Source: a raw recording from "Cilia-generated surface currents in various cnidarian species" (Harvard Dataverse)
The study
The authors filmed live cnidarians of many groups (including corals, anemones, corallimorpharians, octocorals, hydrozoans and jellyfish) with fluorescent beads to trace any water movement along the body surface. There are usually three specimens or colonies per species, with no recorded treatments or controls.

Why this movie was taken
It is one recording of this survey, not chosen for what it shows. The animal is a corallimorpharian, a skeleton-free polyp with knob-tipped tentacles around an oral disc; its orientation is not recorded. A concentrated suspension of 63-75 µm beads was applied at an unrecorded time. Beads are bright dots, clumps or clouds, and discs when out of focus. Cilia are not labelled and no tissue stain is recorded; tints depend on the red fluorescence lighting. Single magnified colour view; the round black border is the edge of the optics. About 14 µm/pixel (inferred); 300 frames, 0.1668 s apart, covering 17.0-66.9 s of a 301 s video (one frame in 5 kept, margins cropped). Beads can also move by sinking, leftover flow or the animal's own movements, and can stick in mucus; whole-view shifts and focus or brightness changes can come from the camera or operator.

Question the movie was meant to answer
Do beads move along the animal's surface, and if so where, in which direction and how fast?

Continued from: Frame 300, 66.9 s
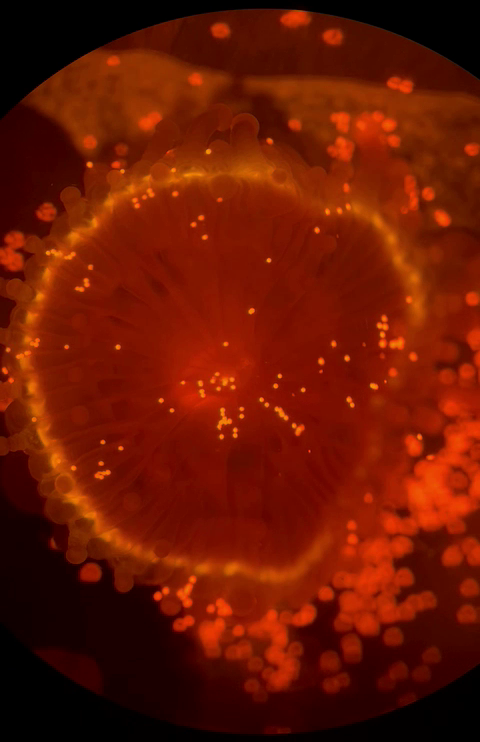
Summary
The polyp moved beads along its disc and took some into its mouth while disc and knobbed tentacles stayed expanded from 17.0 to 66.9 s; one flank of the margin drew in by only about 0.2 mm. Transport was first detectable at 18.3 s. By 26 s, beads converged on the central rise from opposing sides at roughly 0.1 mm/s. From about 26-31 s, most beads farther out crept marginward, except beside the bead bed; by about 55 s this creep had nearly stopped.

The rise bears a lip-edged slit. From about 40 s, beads lined up along it were cut off by the lip edge and vanished while neighbours stayed sharp; two went in turn at one end, by 53.2 and 56.5 s. Beads there fell from about 30 at 18.3 s to about 10 at 51.9 s, although some two dozen arrived and only one was seen to leave.

Bed-facing beads did not simply converge: several ran out and back on loops about 0.5 mm long, at about 0.1 mm/s. Blurred beads, probably overhead, moved at 0.1-0.7 mm/s, often against the sharp beads beneath, so background flow was also present. Cilia, probably working with mucus, remain the likeliest driver, but neither was seen.

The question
Yes for where, which way and how fast. Beads move inward near the centre at about 0.05-0.15 mm/s, and outward over much of the outer disc at 0.01-0.06 mm/s, occasionally 0.09. The divide lay about 1.2-1.9 mm from the centre, but beside the bed inflow reached almost to the bright band, fastest near 55 s. One marginal group was carried 1.0-1.6 mm, across the band to the tentacle bases.

The cause is less clear. Opposed directions and closed loops exclude one uniform current, but swirling flow, sliding under gravity and mucus movement are not excluded. In other anthozoans, ciliary flow runs up to the mouth and then out toward the tentacles (PMC13319206), and 0.2-0.5 mm surface vortices vanish when cilia are arrested (PMC7200650). Of two other polyps filmed, one also drew beads to its mouth, after early outflow near its margin; in the other, outward motion prevailed. Transport along the tentacles and column is not resolved.

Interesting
First, one relaxed disc may feed and clean at once, with inner beads carried mouthward and outer ones to the tentacle bases. I am confident of the two zones, less so of their function. Track beads in still water with the animal level and then tilted, image ciliary beat by sector, and compare food-coated with plain beads.

Second, the polyp takes in inert beads without any tentacle response. I am confident that beads pass under the lips, and unsure whether they reach the gut or are later rejected, or whether cilia or lip muscle draws them in. Side-view filming and a later check for beads in the gut would test this.

Third, bed-facing beads circulate and also form short radial files that bunch and stretch. Eddies between opposed ciliary fields, mucus strands or grooves over mesentery insertions could do this. I am sure of the loops and files and unsure of the cause. Stain mucus with fluorescent lectin, map the mesenteries, and see whether loops and files recur in the same places, and whether they stop when cilia are arrested.

